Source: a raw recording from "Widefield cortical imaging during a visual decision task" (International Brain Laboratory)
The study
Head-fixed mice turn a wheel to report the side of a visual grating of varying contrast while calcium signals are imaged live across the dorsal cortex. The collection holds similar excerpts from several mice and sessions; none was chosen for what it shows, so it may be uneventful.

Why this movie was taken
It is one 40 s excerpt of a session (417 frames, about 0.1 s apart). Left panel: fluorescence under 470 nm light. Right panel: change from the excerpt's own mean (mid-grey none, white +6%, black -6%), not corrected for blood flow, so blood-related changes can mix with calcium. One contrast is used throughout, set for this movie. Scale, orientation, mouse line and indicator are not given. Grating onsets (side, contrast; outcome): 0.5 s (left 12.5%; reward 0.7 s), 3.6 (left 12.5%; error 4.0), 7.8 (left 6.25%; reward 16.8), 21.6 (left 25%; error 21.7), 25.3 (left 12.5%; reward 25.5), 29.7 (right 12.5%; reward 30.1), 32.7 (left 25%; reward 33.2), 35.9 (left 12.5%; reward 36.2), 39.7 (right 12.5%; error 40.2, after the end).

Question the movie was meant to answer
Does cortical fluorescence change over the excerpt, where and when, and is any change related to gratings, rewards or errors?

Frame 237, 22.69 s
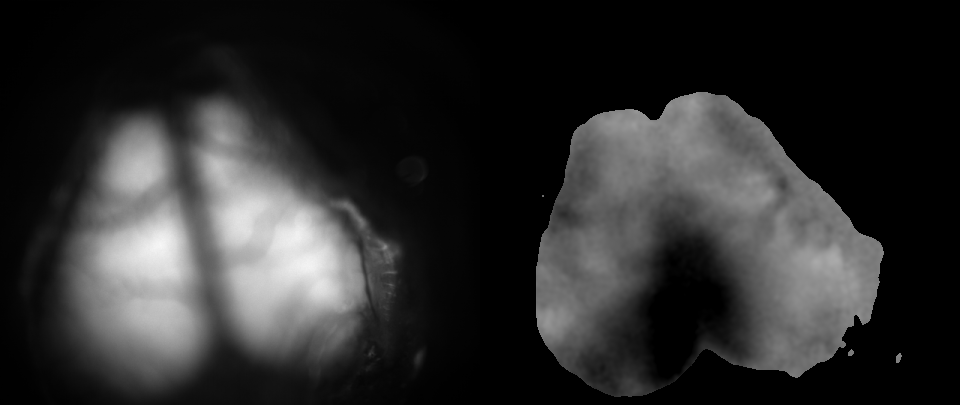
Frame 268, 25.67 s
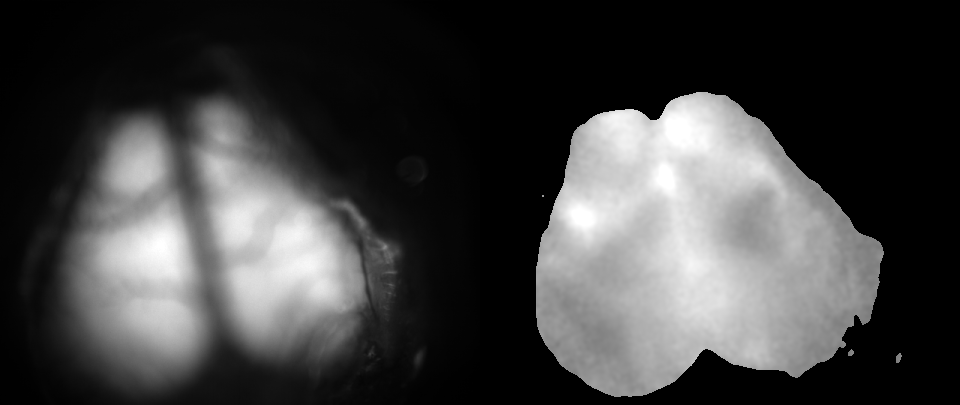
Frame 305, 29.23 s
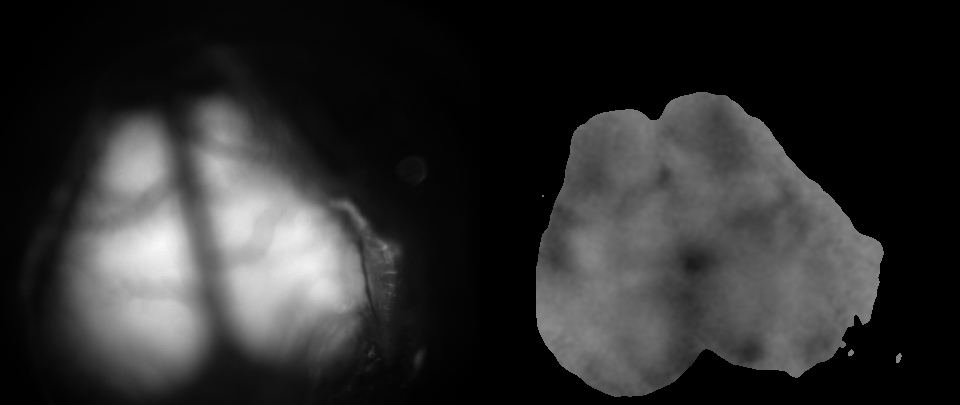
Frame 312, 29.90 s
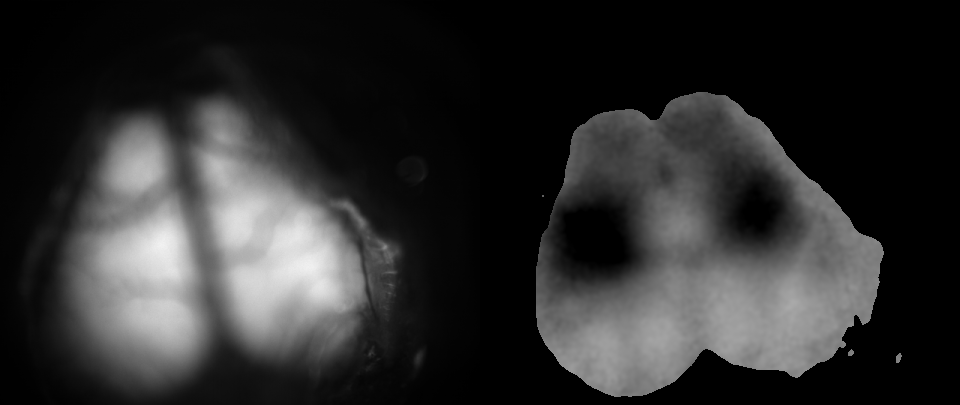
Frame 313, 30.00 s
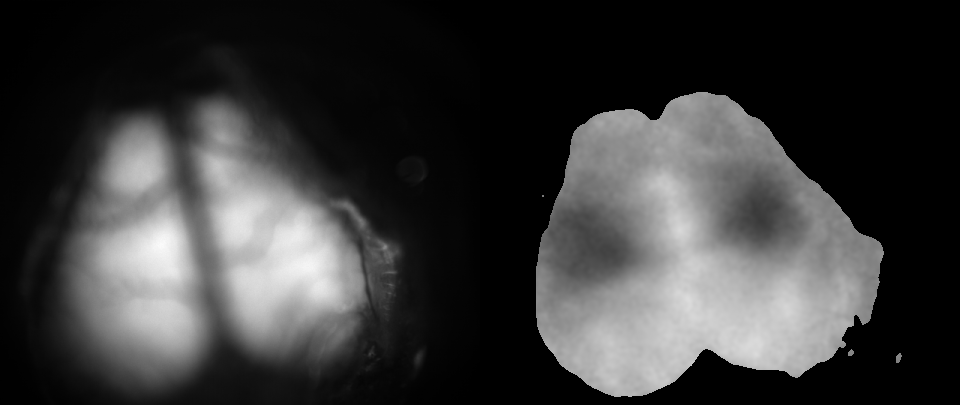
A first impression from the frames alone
Low states start at the midline and pass to lateral sensorimotor cortex on both sides. Seen: retrosplenial cortex is low at 22.69 s and paired lateral patches are low by 23.17 s and at 23.94 s. The same order recurs at 29.23 then 29.71 s and at 37.02 then 37.50 to 37.69 s, the midline having recovered by then in the last case. Recoveries and activations near 10.67 to 11.35 s follow the same order. Inference: this may be a travelling change of cortical state, or two areas driven at different delays by one behavioural or arousal signal. My notes record shorter lags (0 to 0.1 s) in two other sessions of this mouse, so the lag may depend on state.

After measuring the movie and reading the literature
Midline cortex changes slightly before lateral sensorimotor cortex
In six of six recordings from four mice, slow brightness changes in the rear midline of the cortex ran about 0.1 to 0.3 seconds ahead of paired areas further out, more likely because the midline signal is faster than because a wave travels, but blood flow and movement were not measured.

Not testable here: blood correction, movement, pupil, quiet versus active periods. The cause of what follows is therefore inferred.

Large two-sided brightenings and dimmings cross this mouse's cortex. Posterior midline cortex (probably retrosplenial, judged by position) tends to reach its extremes before paired lateral patches, probably sensorimotor. The change panel clips there, so I measured the unclipped fluorescence panel.

All 3 named lows have earlier midline troughs, by 0.29, 0.58 and 0.48 s. But the fall clearly begins at the midline in only 1 of 3 (29.2 s); in the other two the half-falls are within about a frame, and the midline simply recovers first. Falls at 10 and 14 s are reversed. In this movie the midline is first in 9 of 9 rises but 4 of 7 falls; across six movies, 37 v 6 rises and 33 v 16 falls, ties excluded. A midline dip does not predict a lateral fall (37% v 35% by chance). So the title, 'low states start at the midline and pass outward', is too strong.

The whole-movie lead is positive in 6 of 6 movies from four mice: 0.25-0.28 s in four movies (FD_28, FD_24), but 0.12 s in FD_21 and 0.08 s in FD_36, where it is marginal and falls go the other way. The three FD_28 sessions agree once smoothed, so the suggested session difference is not supported, although lag varies from 0.09 to 0.46 s within the main movie.

A travelling wave is unlikely. Phase is near zero above about 1.25 Hz in 6 of 6, unlike a synthetic delay. Pixels in between are mostly mixtures of both ends, gaining at most 0.041 from a delayed term, against 0.128 for a noise-free synthetic wave; optical blur weakens this test, and one movie fits poorly. A slow filter of the midline signal beats a delay in 6 of 6 cross-validated comparisons, but smoothing plus delay is close and wins in one. I favour a shared change seen through fast midline and slower lateral responses, at about even odds.

Blood is the main rival. A simulated absorption signal confined to the midline reproduces the phase pattern. At moderate strength it gives 0.03-0.11 s, enough for FD_36 and FD_21 but not for the larger lags.

The record has no paper. Midline-first order is known in sleep and anaesthesia (PMC7096182) and area timescales in task-performing mice (PMC9203055). What remains new is the awake, slow-only lag, if it survives correction.

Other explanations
1. Unequal blood-flow contamination (about 0.22, raised). Untested directly: no correction channel. In simulation, a delayed absorption term added only to RSP gave a lead with zero phase at fast frequencies, as observed. It was too small at moderate strength (k=0.4: 0.03-0.11 s; k=0.8: 0.06-0.22 s, vs 0.25-0.28 s in FD_28), but could explain all of the 0.08-0.12 s in FD_36 and FD_21 and part elsewhere. Against as whole cause: rises lead 37 v 6, some within 0.1-0.2 s.
2. Two areas driven at different delays by movement or arousal signals (about 0.17). For: early rises cluster near trials; lag varies 0.09-0.46 s between thirds of the main movie. Against: no constant delay across frequency. Shares 'common drive' with the best explanation; needs wheel, video, pupil.
3. Travelling wave outward (about 0.06). Against: mixing test 6 of 6, fast phase near zero 6 of 6, lag map with focal late patches. Caveat: optical blur itself creates mixing, and the positive control had no noise.
4. RSP drives SS (about 0.05). RSP to SS prediction exceeds its null clearly in 3 of 6 movies (other FD_28 11-14, FD_24, FD_21), is at the null in FD_28 11-30 (0.028 v 0.028) and FD_36 (0.025 v 0.026), and below in main; SS to RSP exceeds its null in 4 of 6. No consistent direction.
5. Display clipping makes the black patches striking but not the lag, which is in the unclipped panel.

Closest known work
Nearest: PMC7096182 (opened by passages): voltage/glutamate imaging around hippocampal ripples under urethane and in head-restrained sleep; medial-to-lateral order of activation peaks, citing Greenberg 2018 for retrosplenial as likeliest start of posterior-medial to anterior-lateral slow waves. Same: midline first. Differs: sleep/anaesthesia, ripple-triggered, reported as propagation.
PMC9203055 (opened by passages): widefield GCaMP6f in a decision task; activity time constants differ between areas, slower frontal, intermediate RSC, faster visual. Same: area-specific timescales. Differs: its seven listed areas include no somatosensory area; no RSC-lateral lag in the passages read.
PMC13313688 (opened by passages): RSC first to show context discrimination after a whisker stimulus. Same: RSC early. Differs: stimulus-evoked.
PMC10120783 (opened by passages): S1 largest activation in steady walking after cortex-wide start. Same: sustained somatosensory signal. Differs: no such lag in the passages read.
PMC13345138, PMC8385384, PMC11116703, opened by passages: no such lag in the passages returned.
What is left as new: an awake, in-task RSC-before-lateral lag confined to slow frequencies, if it survives blood correction.

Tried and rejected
Pure delay (worse than exponential, 6 of 6 cross-validated). Travelling wave (mixing test, synthetic control). RSP troughs as triggers of SS lows (37% v 35% chance). Directed prediction (no consistent direction). Clipping as sole cause. ROI choice and drift (lag unchanged: jitter 0.25-0.29 s, drift-removed 0.28 s in main). Difference between FD_28 sessions: raw lags 0.22, 0.14, 0.04 s, smoothed 0.28, 0.25, 0.25 s, so the first reader's shorter lags are probably pulled to zero by the fast component; state dependence itself is untested, and lag varies within sessions. Averaged half-crossing values were unstable (e.g. -1.02 s) and not used. A check failed (syntax). Could processing produce the lag? Subtracting the excerpt mean cannot shift timing, and ROI averaging and position did not. Frame thinning could alias signals above 5 Hz (such as heartbeat) into the fast midline component; optical blur mixes areas; 40 s excerpts hold few independent events. Raw frame rate is not recorded here.

